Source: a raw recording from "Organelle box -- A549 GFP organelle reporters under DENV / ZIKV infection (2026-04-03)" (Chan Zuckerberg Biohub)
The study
Live A549 human lung adenocarcinoma cells, each well carrying one GFP-tagged organelle marker, were imaged in 3D every 6 h on a spinning-disk confocal, either uninfected (two wells) or infected with Dengue or Zika virus. The collection lets organelle markers and cell appearance be compared across conditions.

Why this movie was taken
It is one field of an uninfected control well (A6), one of 17 uninfected fields with this marker; nobody chose it for what it shows. Left panel: GFP-tagged MAP1LC3B, a marker for autophagosomes, as a maximum projection that may not span the cells' whole depth, shown with gamma 0.7; the brightest parts can saturate. Right panel: label-free phase of the same field, one plane. Both are grey; no separate nuclear, membrane or infection channel is shown. Scale 0.352 µm per pixel. Only 4 frames, at 0, 6, 12 and 18 h after the first, so cells can move, divide or detach unseen between frames. Bleaching, drift and focus are uncorrected. Fields of one well may overlap and are not independent replicates.

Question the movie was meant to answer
Without virus, how are the MAP1LC3B signal and the cells' number, shape and arrangement seen over 18 h, and do they change?

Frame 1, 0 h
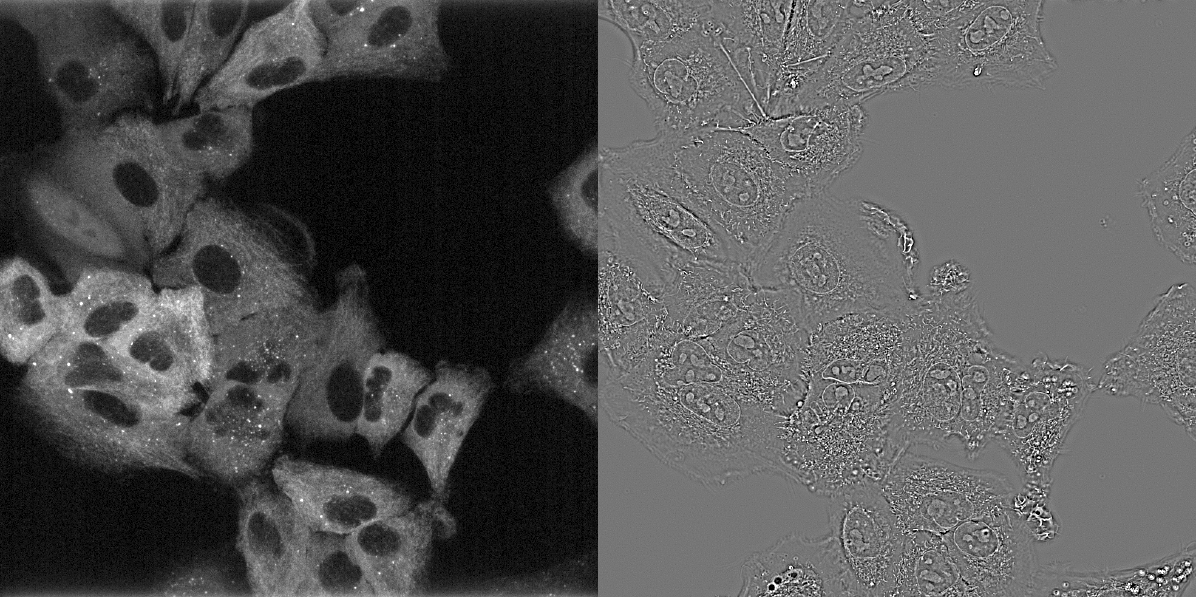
These A549 cells, a lung adenocarcinoma line, form a loose epithelial sheet with about a third of the field still open substrate, leaving room to spread, migrate and divide. Each carries GFP-tagged LC3B. Autophagy-competent cells keep much of this protein soluble in the cytosol; when autophagy starts, it is coupled to lipid and anchored on the growing autophagosome, which later fuses with a lysosome. Diffuse signal therefore mostly reports the soluble pool, and bright puncta are candidate autophagosomes. Puncta counts reflect formation minus clearance, so they cannot give flux alone. This uninfected well sets the baseline against which Dengue or Zika effects can be judged.

At the start, the soluble pool dominates: LC3B fills the cytoplasm and is largely excluded from nuclei, with only scattered puncta in most cells, consistent with low basal autophagy. Two places are richer: the centre of the island, where small puncta cluster beside several nuclear profiles, and a cell across the gap. Neighbours differ severalfold in brightness, probably through expression or thickness. One elongated, dim cell is different: LC3B fills its nucleus and spares the nucleoli seen in phase. In other lines soluble EGFP-LC3 is commonly nuclear (PMC2843706), so this is probably a different partition of the soluble pool, not autophagy. Spread cells show a faint fibrous texture, possibly microtubule association. Refractile vesicles already crowd the cell at the island's tip. Most cells are flat with intact nuclei and nucleoli, and none is clearly rounded for mitosis.

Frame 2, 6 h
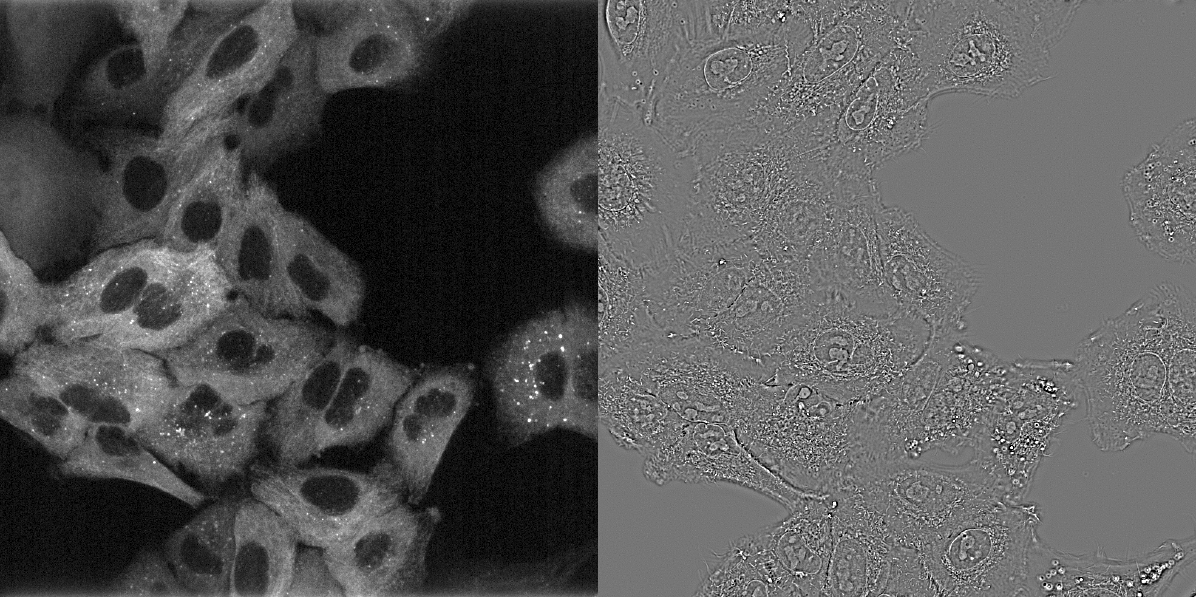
Autophagosome-like structures become coarser in a subset of cells while the soluble LC3B pool still dominates. The cell across the gap, already punctate, changes most: its puncta are larger and brighter and gather along one side of its nucleus. The cell with several nuclear profiles, apparently the same one as before, gains a few brighter clusters without more puncta overall. What is probably the same bright cell pair, or single binucleate cell, has its two nuclei closer together and many puncta beside one of them, probably in the centrosomal region where autophagosomes meet lysosomes. Faster formation or slower clearance would both fit. Neighbours stay mostly diffuse and puncta per cell area do not rise across the field, so this is not a uniform response.

The sheet is remodelling: cells shift and elongate, and two nuclei lie side by side near the free edge where one was obvious, from migration or an unseen division. A large, hazy cell at the left margin again has LC3B at least as bright over its nucleus as around it; it may be the earlier nuclear-positive cell, rounder now. In phase, refractile vesicles still fill cells at the island's tip. About half have an LC3 punctum within 0.7 µm, against about a third expected by chance, so a few may be autophagic or lysosomal, but most are probably lipid droplets or other vacuoles.

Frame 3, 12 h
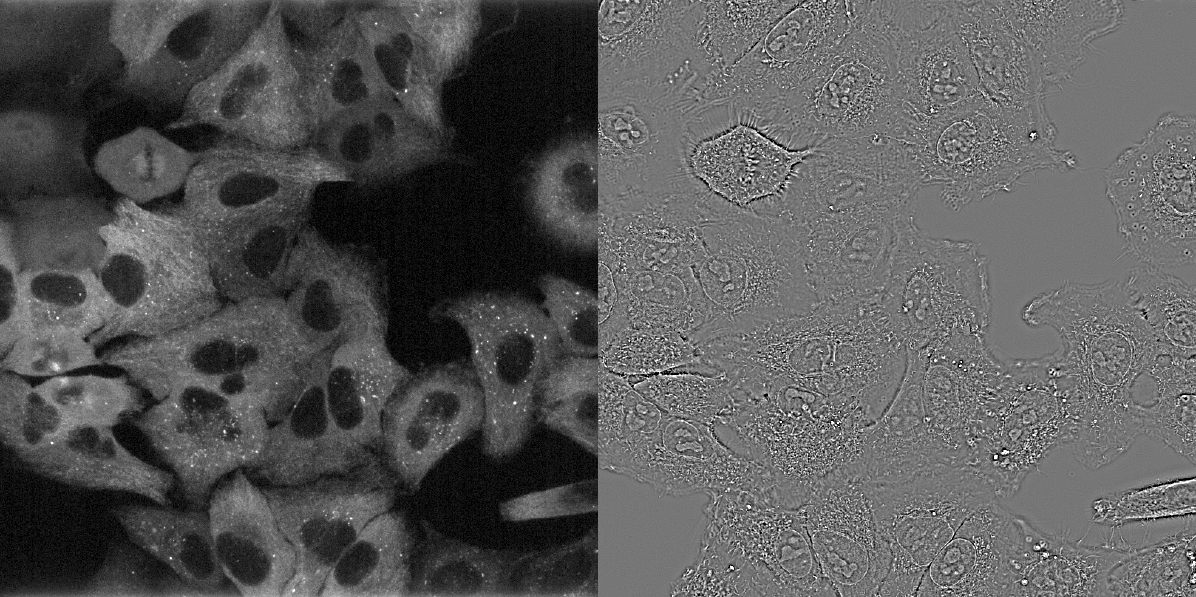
The uninfected population is cycling: one cell in the island's upper part is in metaphase, and another has apparently just divided. In the first, chromosomes excluding LC3B line up as a metaphase plate seen edge-on. In phase, the cell has drawn in, leaving fine retraction fibres. LC3B fills the cell, consistent with nuclear envelope breakdown, and is about 1.5 times brighter on both sides of the plate than in the rest of the cell, where the spindle should lie. Microtubule binding would fit, but so would exclusion of organelles from the spindle. Few puncta are evident. Other work agrees that LC3 puncta fall in mitosis but disputes whether formation is repressed (PMC7138195) or flux stays active (PMC5129964). In the left-hand cluster, two compact cells lie face to face with small, irregular nuclei, each with a bright LC3B patch beside its nucleus on the side facing its partner. They are probably new daughters, their patches marking centrosomal membranes or remnants of the division microtubules.

Elsewhere, puncta change cell by cell. They increase beside one of the paired nuclei near the island's tip, but become less prominent in the multinuclear-looking cell and in the probable counterpart of the punctate cell across the gap. Thus the 6 h accumulation was not a sustained, field-wide rise. The cell across the gap now lies with its flank against the tip cell, whose thin edge it already nearly touched at 0 h, and sends a curved protrusion into the open substrate, so spreading and migration continue alongside division. At the left margin a dim cell again holds LC3B in its nucleus around dark nucleoli.

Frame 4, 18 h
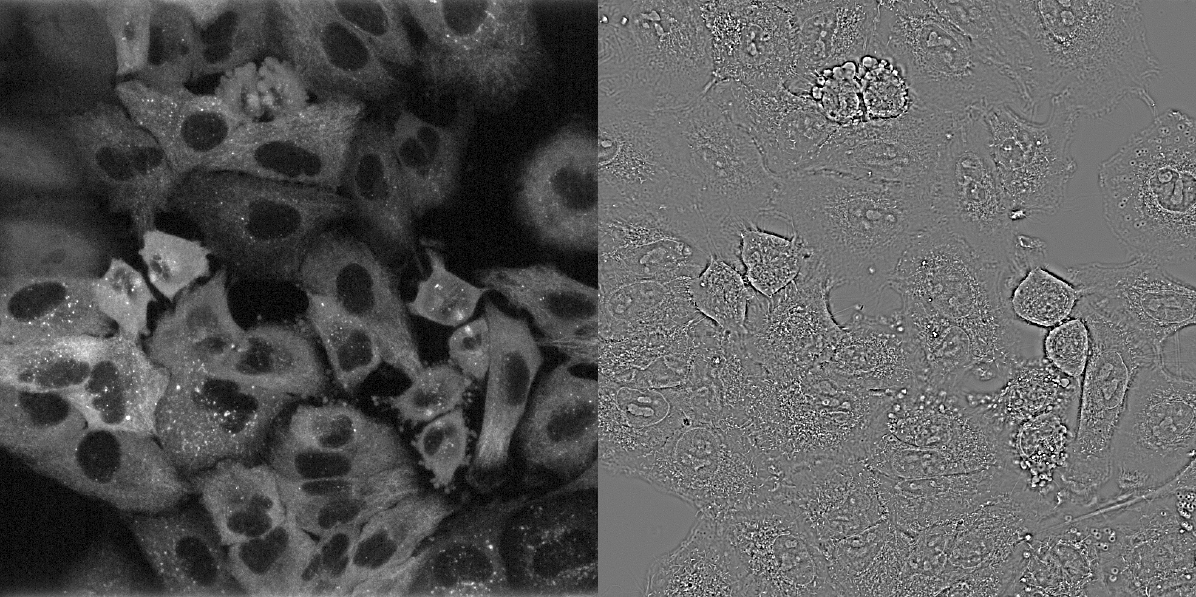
Division now dominates the remodelling of this uninfected sheet. Small, compact cells sit in adjacent pairs, one beside the left-hand cluster and two where island and right-hand cells meet. Their small nuclei and partly spread bodies suit daughters early in G1, reattaching after unseen mitoses. In the two pairs by the gap, each cell also has a bright LC3B patch beside its nucleus on the side facing its partner, as in the pair at 12 h. The left-hand pair is bright throughout, probably from thickness more than extra protein. The metaphase cell is gone, but its daughters cannot be assigned confidently.

Near the top, two rounded lobes are separated by a deep furrow, each with a small nucleus and an LC3B patch facing the furrow, and blebs crowd their outer surface. This is most likely late cytokinesis; dividing cells normally bleb at their poles (PMC8065111), although this blebbing is heavy and death cannot be excluded. The lower compact pair near the gap has beaded edges and is packed with refractile vesicles. It lies where the vesicle-filled tip cell was, so it may be that cell's daughters; its beads need not mean death.

LC3B puncta coarsen again beside the nuclei of the central multinuclear-looking cell and are stronger in bright cells to its left, while the probable counterpart of the cell across the gap has almost none and many neighbours stay diffuse. Autophagosome load thus appears to fluctuate cell by cell, without showing flux. Small gaps open within the island as the larger gap partly fills, and cells now cover over nine-tenths of the field, so the uninfected baseline includes division, crowding and variable puncta.

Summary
LC3B cycles between a soluble pool and lipid-anchored protein on autophagosomes. In these uninfected A549 cells the soluble pool dominates throughout, filling cytoplasm and mostly sparing nuclei, which fits low basal autophagy; a few dim cells at the left margin instead hold it in the nucleus. Puncta, the candidate autophagosomes, are scattered at 0 h, with richer cells in the island's centre and across the gap. They coarsen in a few cells at 6 h, most clearly across the gap and modestly in the multinuclear-looking cell. They become less prominent there at 12 h. At 18 h they coarsen again in the multinuclear-looking cell and are stronger in nearby bright cells, but nearly vanish from the probable counterpart of the cell across the gap. Because puncta balance formation against clearance, these changes do not give flux.

Meanwhile the sheet remodels. Cells shift and elongate by 6 h. At 12 h one cell is in metaphase, with LC3B about 1.5 times enriched on either side of the plate, a compact pair looks newly divided, and a cell from across the gap lies against the island. By 18 h three more compact pairs suggest recent divisions, a furrowed, blebbing cell is probably completing cytokinesis, and the gap has partly filled.

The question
The movie answers partly. LC3 stays mainly diffuse in all four frames, with puncta varying between cells and over time but no sustained, field-wide rise: puncta per cell area stay within about a quarter of their starting value. By eye, distinguishable nuclei increase from just under thirty at 0 h to about fifty at 18 h, and cells go from covering about two-thirds of the field to over nine-tenths. Three other uninfected fields fill to a similar extent. Division probably contributes, supported by metaphase and a compact pair at 12 h and more pairs at 18 h, but entry from outside the field and multinucleate cells also affect that count. Most cells remain flat and spread; arrangement changes from a loose island beside open substrate to a more crowded, partly connected sheet. Six-hour gaps prevent reliable lineages, and one field cannot describe the whole control population or reveal viral effects.

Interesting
1. A multinuclear-looking cell, probably the same one in all frames, repeatedly carries perinuclear puncta. Failed cytokinesis or a lobed nucleus could accompany altered autophagy. The association is suggestive, with low confidence in any causal link. DNA and membrane labels, with and without bafilomycin, would resolve nuclear number and separate formation from clearance.

2. LC3B follows the division apparatus. It is enriched beside the metaphase plate at 12 h, and in probable daughters at 12 and 18 h it forms a bright patch beside the nucleus, facing the partner. A dividing cell in the other uninfected well has LC3B concentrated between its separating chromosomes. It could bind spindle microtubules, collect with centrosomal membranes, or be shaped by organelle exclusion. I am confident of the pattern, but not the mechanism. Compare free GFP and lipidation-deficient LC3B alongside a tubulin label, with brief nocodazole treatment.

3. A few dim cells at the left margin hold LC3B in the nucleus, sparing nucleoli, while most nuclei exclude it. A binucleate cell in the other uninfected well does the same at 0 and 18 h. In COS-7 and HeLa cells soluble EGFP-LC3 is nuclear-enriched (PMC2843706), so these cells may differ in expression or in the tagged product. I am fairly confident of the pattern, not its cause. A nuclear label with GFP and LC3 antibodies would test it.

4. Refractile vesicles crowd cells at the island's tip from 0 h, with only partial LC3 overlap. They may be mostly lipid droplets or vacuoles outside the autophagosome pool. Their presence is clear, but their identity is uncertain and the single phase plane limits matching. Neutral-lipid and lysosome dyes in matched z-stacks would test this.

